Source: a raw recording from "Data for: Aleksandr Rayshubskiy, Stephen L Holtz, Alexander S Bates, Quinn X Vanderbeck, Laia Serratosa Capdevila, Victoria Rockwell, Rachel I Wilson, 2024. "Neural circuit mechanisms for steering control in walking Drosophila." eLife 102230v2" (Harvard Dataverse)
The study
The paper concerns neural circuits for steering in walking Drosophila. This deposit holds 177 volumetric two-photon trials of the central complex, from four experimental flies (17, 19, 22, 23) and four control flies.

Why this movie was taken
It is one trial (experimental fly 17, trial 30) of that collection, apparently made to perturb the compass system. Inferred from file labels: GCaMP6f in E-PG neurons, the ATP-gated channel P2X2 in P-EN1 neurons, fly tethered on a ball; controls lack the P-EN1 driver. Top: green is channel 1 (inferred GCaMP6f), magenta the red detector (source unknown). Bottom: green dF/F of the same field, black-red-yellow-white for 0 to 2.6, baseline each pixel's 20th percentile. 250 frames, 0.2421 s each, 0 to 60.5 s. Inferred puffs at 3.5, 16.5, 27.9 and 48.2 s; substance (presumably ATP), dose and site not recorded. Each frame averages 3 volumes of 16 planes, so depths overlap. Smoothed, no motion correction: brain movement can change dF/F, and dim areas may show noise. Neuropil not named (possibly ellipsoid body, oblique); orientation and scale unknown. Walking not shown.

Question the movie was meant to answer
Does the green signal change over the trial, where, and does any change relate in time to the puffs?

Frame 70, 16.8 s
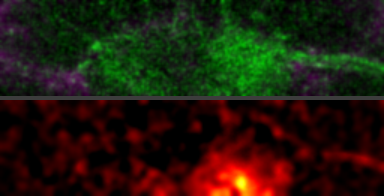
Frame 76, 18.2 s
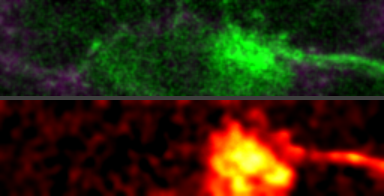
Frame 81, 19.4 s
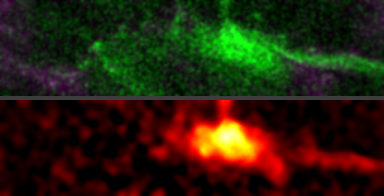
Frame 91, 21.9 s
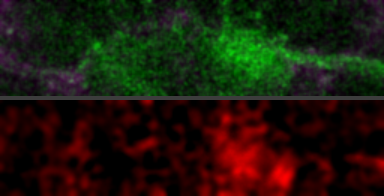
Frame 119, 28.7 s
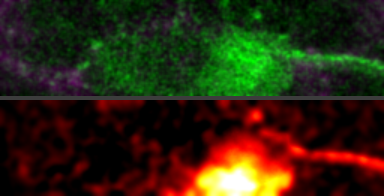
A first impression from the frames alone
After three puffs the E-PG bump reappears close to where it was before the puff. Frames: before puffs 2, 3 and 4 the bump lies on the outer arch (15.6, 27.5, 46.7 s). The puff-timed activity lies at the process-side field edge. A bump is later back near the earlier place at 19.4 s after puff 2, more weakly at 36.2 s after puff 3, and at 57.8 to 60.5 s after puff 4. The opposite flank never takes over. Established: flies holding a goal heading can turn to correct a forced change in the heading signal. Inference: the return may be such a correction, re-anchoring by a visual cue, or a sector the network simply prefers. Delays range from about 3 to 10 s, and the first trial segment does not fit, because the bump did not return to the opposite flank after puff 1. The notes describe the drift but do not compare it with the pre-puff position.

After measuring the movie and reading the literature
Fly compass signal reappears near its earlier place
After three of four puffs in this trial, the fly's internal compass signal was pushed away and later seen again near where it had been, an event the source paper already reports, but here it cannot be told apart from the signal simply visiting its usual place.

The test that would decide the cause, the fly's own turning after each puff, cannot be run on these movies. The test that could be run, a position shuffle, came out against the claim that the bump remembers its place.

The fly's compass is a bump of activity in a ring of E-PG neurons; its place stands for heading. Puffing ATP on P-EN1 neurons makes the compass register a turn that did not happen. The first reader saw the bump return after three puffs. It did: in 3 of 3 puffs with a clear bump beforehand it sat at 64-74 degrees on my approximate coordinate, was moved to about -30 degrees, and was back within 22.5 degrees after 2.6, 13.3 (7.9 in some settings) and 9.2 s. After puff 2 it slid back continuously; after puffs 3 and 4 it faded between. Motion was negligible. Projection and the cut lower edge blur the angles and may hide a bump, but do not create the alternation.

Why it returned is untested. The three earlier places are nearly the same, the bump mostly stays on this side (mean 36 degrees), and after puff 1, which followed only a diffuse signal, it went to the same arch. Across four P-EN1 movies it returned to its own earlier angle after 13 of 14 puffs, but to other puffs' earlier angles in 40 of 43 tests. In fly22_05, the one puff with a clearly different earlier angle was not followed by a return to it. The experimenters timed puffs by hand, so a window that ends with the next puff tends to end with the bump back. The control, without the P-EN1 driver, also returned after 4 or 5 of 8 puffs, though from mostly small shifts. On the other side, puff 2's return was prompt and direct, puff 4's return had no later puff to explain it, and no-puff departures came back less often (14 of 60 in this movie, in shorter windows). I put the usual-sector account at about 50% and compensatory turning for at least one return at about 35%; they overlap, because a fly holding one goal has a usual sector.

The source paper, the nearest I opened, already reports this event: a turn brings the bump back in 40% of trials with a variable delay, in a direction that matches the jump. It analyses stable trials only. It credits Green et al. 2019, which I could not open. Nothing is left as new but a caution about reading this one trial.

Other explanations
(1) Compensatory turning toward a goal caused at least one of the three returns, about 35%. For: the source paper reports it on average in this preparation, in 40% of analysed trials with variable delay; puff 2 returned in 2.6 s along the displacement path. Against: walking data, the needed test, are not shown; the bump was not stable before the puffs; puffs 3 and 4 took about 8-13 s with fades; in fly22_05 the one puff with a clearly different earlier angle (176 deg) was not followed by a return there (none in 13.4 s), and the bump ended near -125 deg, the usual sector of that movie; in fly23_16 the bump went to the opposite flank after the 9.3 s puff before returning. (2) Passive relaxation or a visual cue re-anchoring the bump, about 13%: fits puff 2, fits long delays poorly; cue state not shown. (3) Motion or display artefact, about 2%: see a check.

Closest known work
PMC12279373 (source, opened): the same jump and return in the same preparation, with walking and DNa02 recordings and selection for stable trials; nothing is left as new here beyond a caution about this one trial. PMC7688015 (tried as Green et al. 2019, not in the open collection): known here only through the source paper, which credits it with the jump and compensatory turn, at a less variable delay. PMC10881397 (opened, passages): jumps of a visual environment often cause turning back to the goal; displacement is visual. PMC10881393 (opened, passages): EPG phase moved by virtual rotation; for one analysis, trials were chosen in which the fly returned. PMC5440168 (not opened, abstract): turn-coding neurons update the compass; no return test seen.

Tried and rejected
Motion, duplicates and saturation were checked and rejected as causes. The shuffle of pre-puff positions, not run for the first version, has now been run and does not support memory of position. The needed test, ball rotation and cue state aligned to the four puffs, cannot be run: neither is in the deposit's movies. No-puff starts are only a rough comparison: across the four P-EN1 movies 44 of 147 returned, windows overlapping and shorter; the control gave none to test. Every reference angle from -60 to 105 deg was tried after each puff of the main movie, and most were visited at some time. My first version said the bump was fading before each of puffs 2-4; that was wrong for puff 4. It also left out the control's returns. fly19_11 rejected. Projection, 3-volume averaging and smoothing can distort angle and blur fast paths, and the cut lower edge can hide a bump and look like a fade or limit the apparent jump; they could not by themselves make it alternate between arch and edge.

